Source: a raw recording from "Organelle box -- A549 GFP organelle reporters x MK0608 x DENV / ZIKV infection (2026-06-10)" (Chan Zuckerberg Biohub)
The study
Live A549 human lung adenocarcinoma cells, each well carrying one GFP organelle marker and one mCherry virus reporter, are imaged with or without dengue or Zika virus, and with MK-0608 (an inhibitor of viral genome replication) or its solvent DMSO.

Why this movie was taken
One of 9 fields of the uninfected, DMSO condition (well 012), the baseline for the drug and Zika conditions filmed with this marker. Nobody chose it for what it shows. Top left: GFP-SEC61B (endoplasmic reticulum), a maximum projection that may not span the cells' whole depth. Top right: label-free phase, one plane. Bottom left: mCherry pAL17, a ZIKV translocation sensor; from general knowledge, such sensors are anchored in the endoplasmic reticulum and move into the nucleus once the viral protease cuts them. Bottom right: merge, GFP green, mCherry magenta. Spinning-disk confocal, 0.352 µm per pixel. Four frames, at 0, 6, 12 and 18 h after the first; cells can move, divide or detach unseen between them. Fluorescence has gamma 0.7 and fixed contrast; the brightest parts can saturate. No bleaching, drift or focus correction. Fields of one well may overlap.

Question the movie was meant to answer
Without virus or drug, how do the cells, the endoplasmic reticulum marker and the sensor look, and does anything change over 18 h?

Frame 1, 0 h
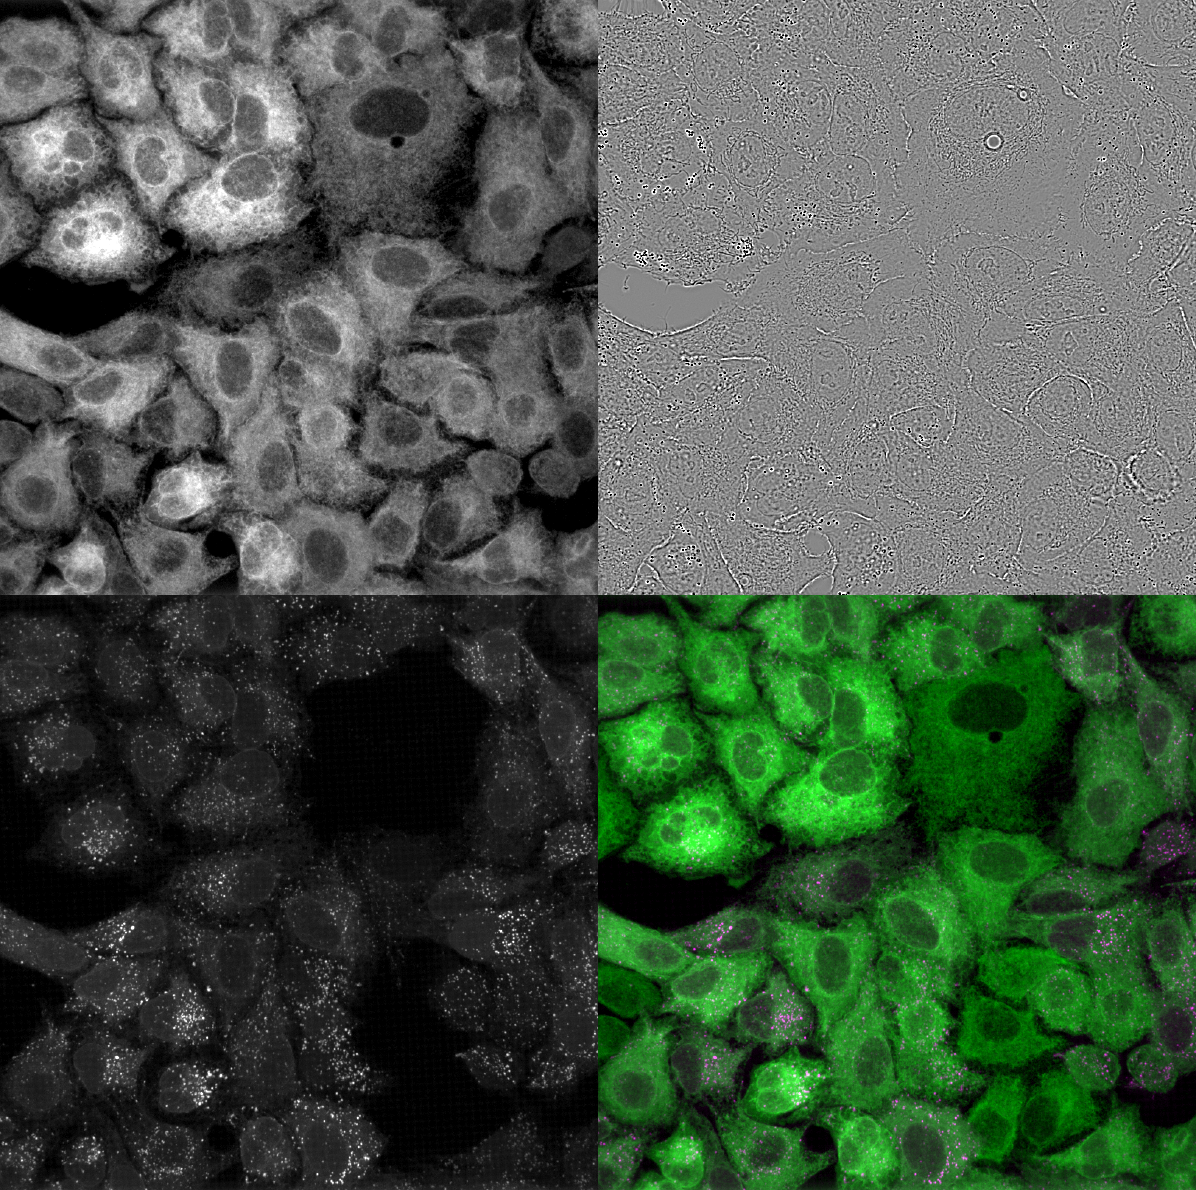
These A549 cells are uninfected and untreated, so they set the baseline for the endoplasmic reticulum (ER) and the virus sensor. SEC61B is a small tail-anchored subunit of the Sec61 channel, through which new secretory and membrane proteins enter the ER. Its GFP tag traces a reticulum that is dense around each nucleus, continuous with the nuclear envelope rim, and thinner toward the cell edge. Dengue and Zika viruses build their replication sites from this membrane, so its normal form and its drift over 18 h must be known first.

The cells form a nearly confluent, spread epithelial sheet with a few gaps. SEC61B level varies widely between neighbours, probably through unequal transgene expression and cell thickness. Several cells have lobed or multiple nuclei, and one very large, flat cell with a huge nucleus is probably polyploid.

The sensor is faint and diffuse with many bright cytoplasmic puncta, often clustered beside the nucleus. No nucleus clearly outshines its cytoplasm, as expected without viral protease. The puncta may be lysosomes holding degradation-resistant mCherry, or sensor aggregates; no marker here distinguishes them. The giant cell and several others show SEC61B but almost no sensor, so they could not report cleavage even if infected.

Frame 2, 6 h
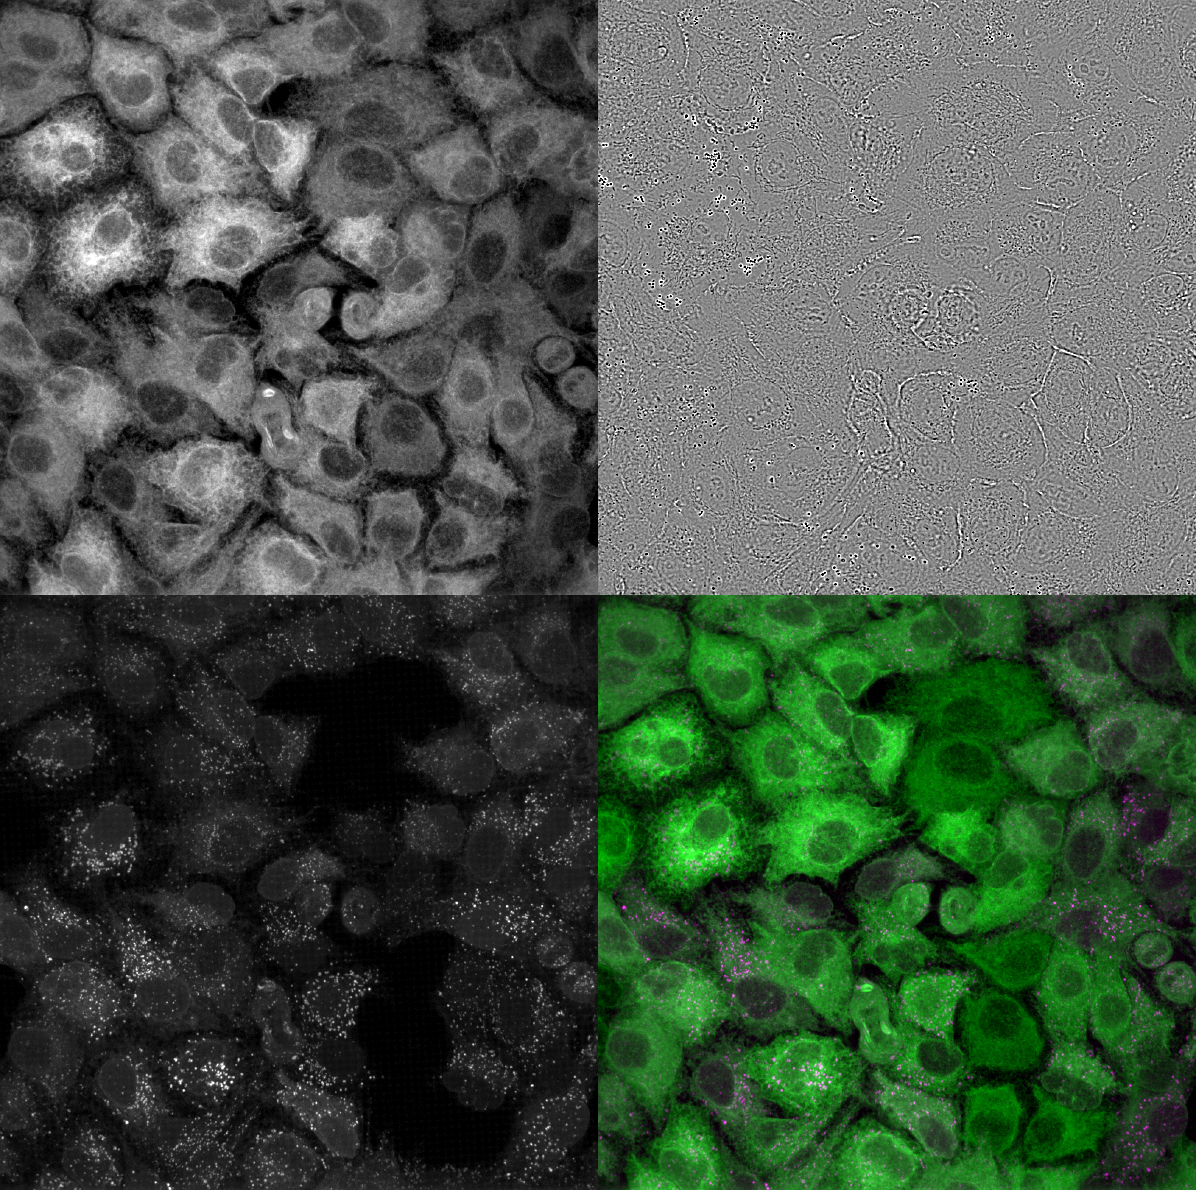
The uninfected sheet kept dividing and rearranging, while its SEC61B-marked ER stayed an ordinary reticulum. Where the giant, sensor-poor cell lay, two flat, equally sensor-poor cells now sit, with nuclei of roughly 190 and 270 µm² against about 390 µm² before. They are probably its daughters, so the giant was not arrested; their nuclei approach those of other flat cells, though polyploidy remains possible. Two compact, rounded cells side by side mid-sheet may be a freshly divided pair, and another such pair sits in the right part of the sheet. A dumbbell-shaped cell below the mid-sheet pair has dense SEC61B patches at one tip and along the flanks of its waist, enclosing two dark zones that lack both ER and diffuse sensor. Two separated chromosome masses would look like this, so late mitosis or cytokinesis is likelier than contraction in death; there is no DNA marker. Spreading or migrating neighbours have nearly closed the gap at the left.

The brightest SEC61B cells keep the looser, lacy network already present at their thin edges. Sensor puncta persist. Some nuclei appear as faint discs matching or slightly exceeding their cytoplasm, but none shows strong accumulation; this sets the protease-free background.

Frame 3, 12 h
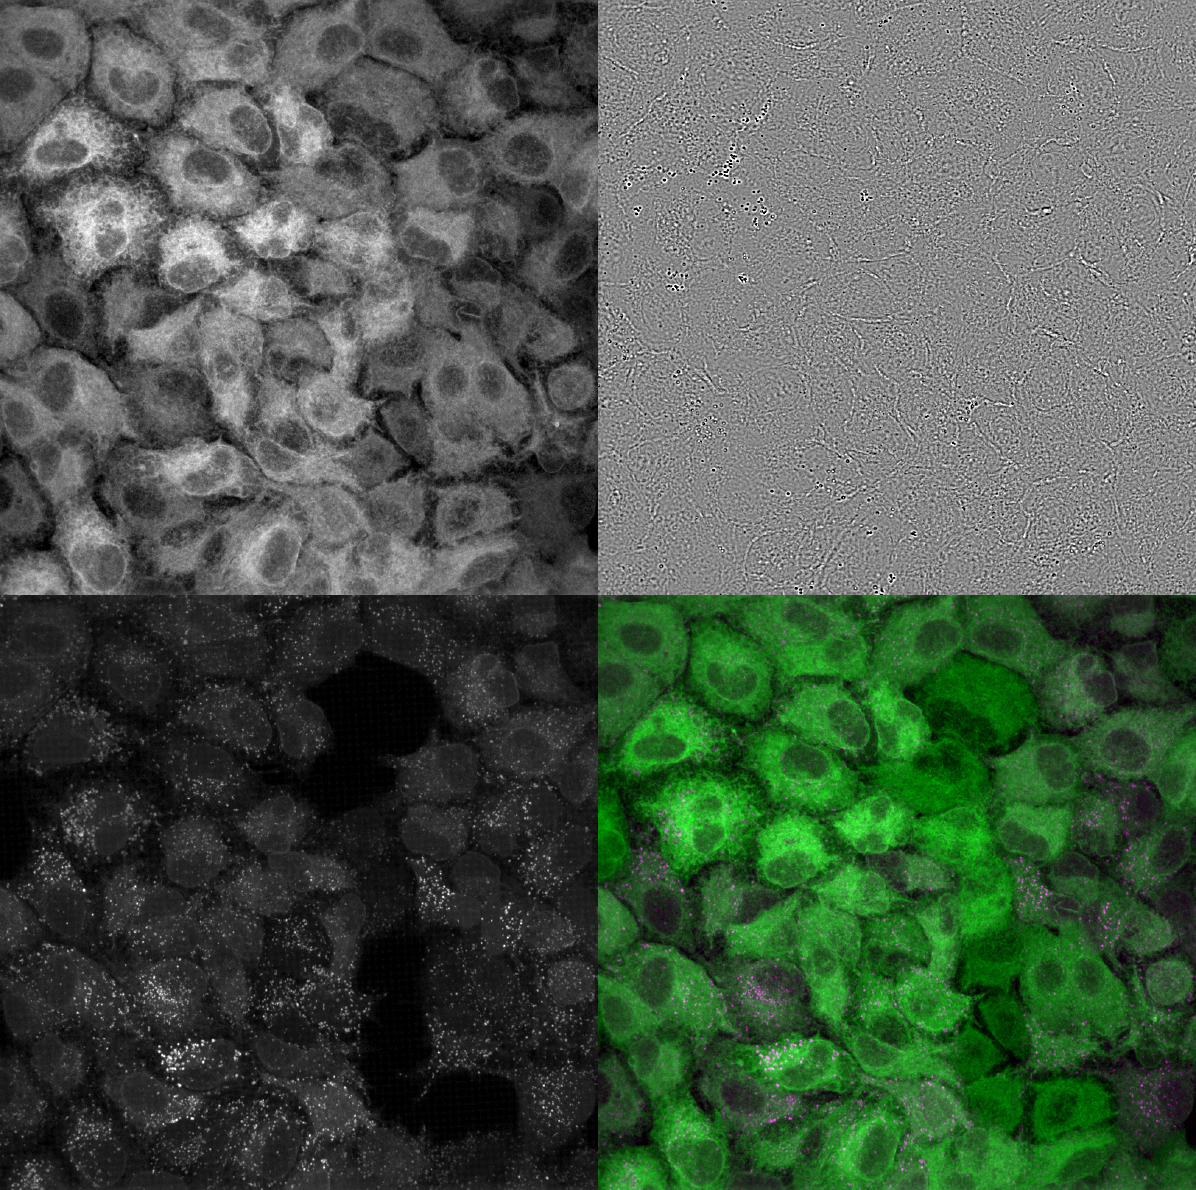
The uninfected sheet is still proliferating and packing more tightly, with no gross ER collapse or virus-like remodelling; ER stress itself has no reporter here. The compact mid-sheet pair and the dumbbell-shaped cell are gone, and spread or elongated cells fill the area without visible remains. This favours division and re-spreading, though unseen detachment is not excluded. Where one large SEC61B-bright cell lay above them, two smaller bright cells now sit side by side, probably its daughters with inherited high expression.

The sensor-poor patch toward the lower right has shrunk by roughly 30% yet holds several smaller cells, so low sensor expression probably passes through division while sensor-bearing neighbours crowd in. A broad cell nearby appears to hold at least two nuclei, from failed cytokinesis or closely overlapping neighbours.

Two adjoining SEC61B-bright cells at the left keep an open peripheral network while neighbours stay dense, which weakens a field-wide focus explanation. The lower one, with small round gaps in its ER, still has many bright sensor puncta beside its nuclear lobes, although they are more spread out than before, so the puncta are long-lived or replenished. No nucleus gains strong sensor signal.

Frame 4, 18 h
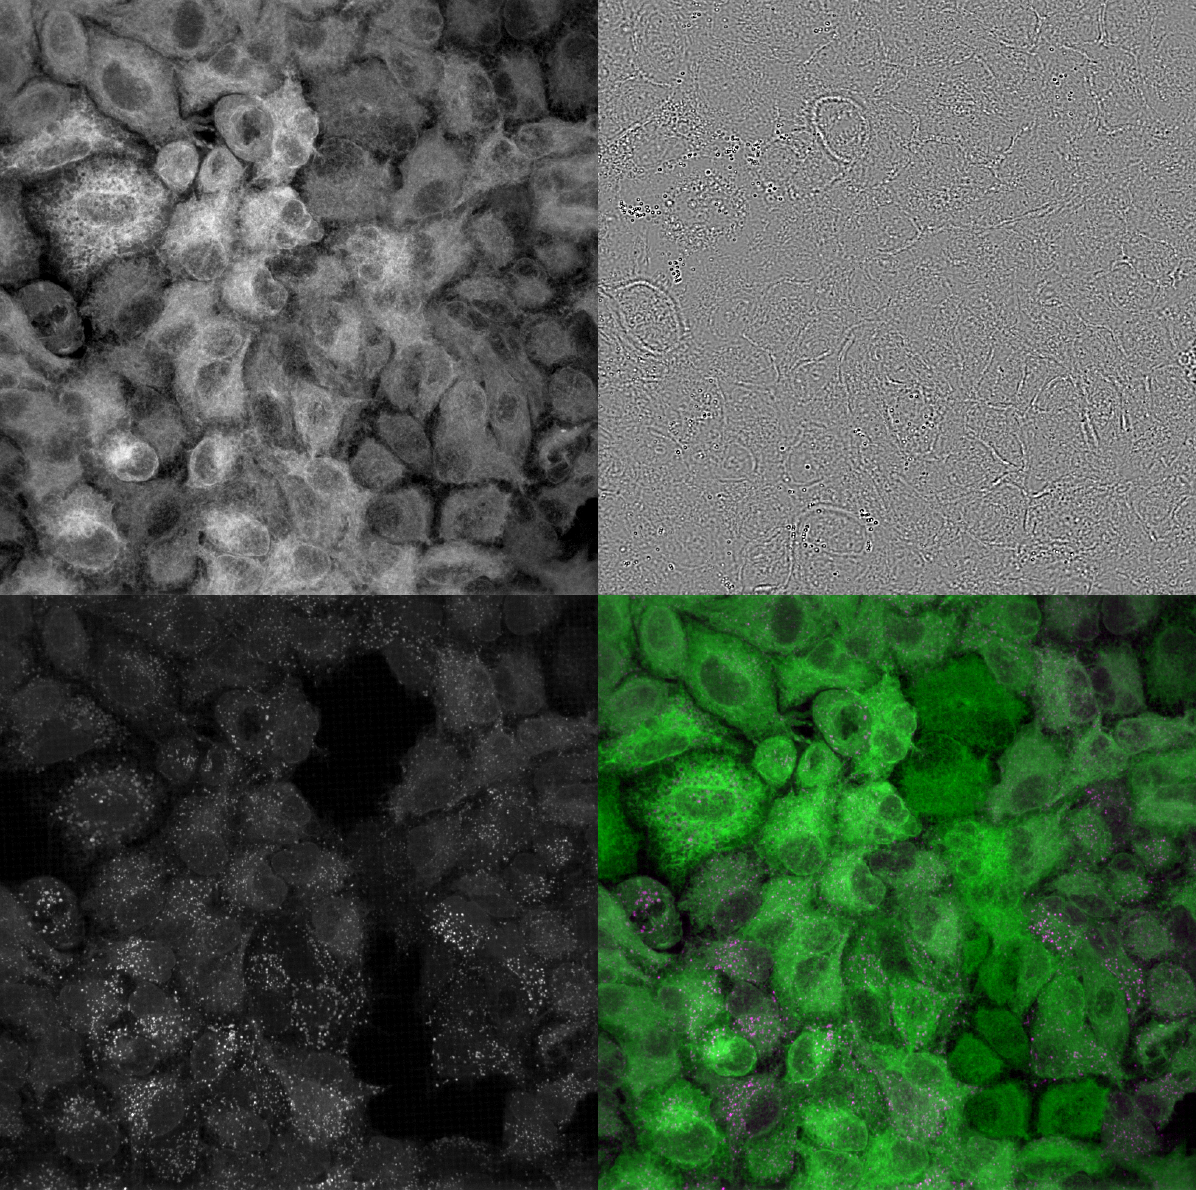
The uninfected sheet is still dividing at 18 h, now with cells that look mitotic. A rounded cell near the left edge and another in the upper sheet have thick refractile rims in phase, and SEC61B surrounds irregular dark zones with no smooth nuclear outline. Diffuse sensor is also about half as bright in these zones as around them, whereas interphase nuclei nearly match their cytoplasm. This fits ER and sensor being excluded from condensed chromosomes after envelope breakdown, though without a DNA marker early death is possible. Two small, compact SEC61B-bright cells beside the upper one are probably new daughters. More small cells now crowd the sheet, and a few carry a bright SEC61B cap on one side of the nucleus, so locally dense ER is not by itself a sign of virus.

The open-network cell at the left, probably the one followed before, is broader, and round gaps still pierce its ER. Few gaps hold a sensor punctum, and the strongest phase granules cluster mainly at its margin, so what fills the gaps is unknown. Its puncta now ring the nucleus instead of forming one cluster.

Sensor-poor patches persist, and no intact nucleus clearly accumulates sensor, so the protease-free background holds throughout.

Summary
These uninfected, solvent-treated A549 cells maintain a continuous ER while growing and dividing. GFP-SEC61B, a subunit of the ER's protein-import channel, marks a dense network around each nucleus, the nuclear envelope rim and a sparser periphery. At 0 h the sheet is nearly confluent, with some gaps and one giant, sensor-poor cell. By 6 h two smaller-nucleated, sensor-poor cells occupy its place, probably its daughters, and the left gap has nearly closed. Compact pairs suggest division, as does a dumbbell-shaped cell with two zones free of ER and sensor. By 12 h the dumbbell and mid-sheet pair have gone without remains, and smaller, more crowded cells fill the sheet. At 18 h two rounded cells look mitotic, with ER and sensor excluded from irregular dark zones. Division itself is inferred across six-hour gaps. The sensor stays diffuse and punctate without strong nuclear accumulation, as expected when no viral protease releases it from the ER.

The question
The movie answers the question partly. All four frames show a reticular ER with widely varying SEC61B levels, and a faint sensor with cytoplasmic puncta and weak nuclear discs. In sampled nuclei, sensor is typically about 0.9 times the perinuclear level at every time; in clearly positive cells of a Zika-infected, DMSO-treated well it exceeds that level five-fold or more by 18 h, so the comparison can detect cleavage. What changes is mainly the sheet: gaps close between 0 and 6 h, and nuclei in the field rise from roughly 55 to about 80 by 18 h, a by-eye count blurred by lobed and overlapping nuclei. No general ER collapse is apparent; bright SEC61B caps beside some nuclei occur without virus. Sensor puncta dim by about a sixth over 18 h, and similarly in two other uninfected fields and the Zika field, which suggests bleaching or focus rather than biology. One field and four time points cannot give division or death rates.

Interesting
Sensor-poor cells show neither diffuse sensor nor bright puncta; the giant cell matches an empty gap. The puncta therefore probably contain sensor rather than autofluorescent material (moderately confident; an uninfected field of the same well has a cell with faint puncta but hardly any diffuse sensor). mCherry persists in lysosomes in other work [PMC3931630], so a lysosome dye and mCherry antibody would test whether they are lysosomal deposits or aggregates.

Sensor-poor cells stay in contiguous patches throughout, around the giant cell's former place and toward the lower right, while retaining SEC61B. This suggests heritable loss or silencing of the sensor transgene (moderately confident). Frequent imaging for lineage tracing, then sorting and measuring sensor DNA and transcript, would separate the two.

One SEC61B-bright cell has an open peripheral ER from the start and round gaps by 12 h and at 18 h, with no steady increase in gaps. Its sensor puncta meanwhile spread from a cluster into a ring around the nucleus. High SEC61B expression, cell thinning or unlabelled vesicles or droplets could open the network (low confidence; one cell). Lipid and lysosome dyes, stress reporters and graded SEC61B expression could distinguish these.

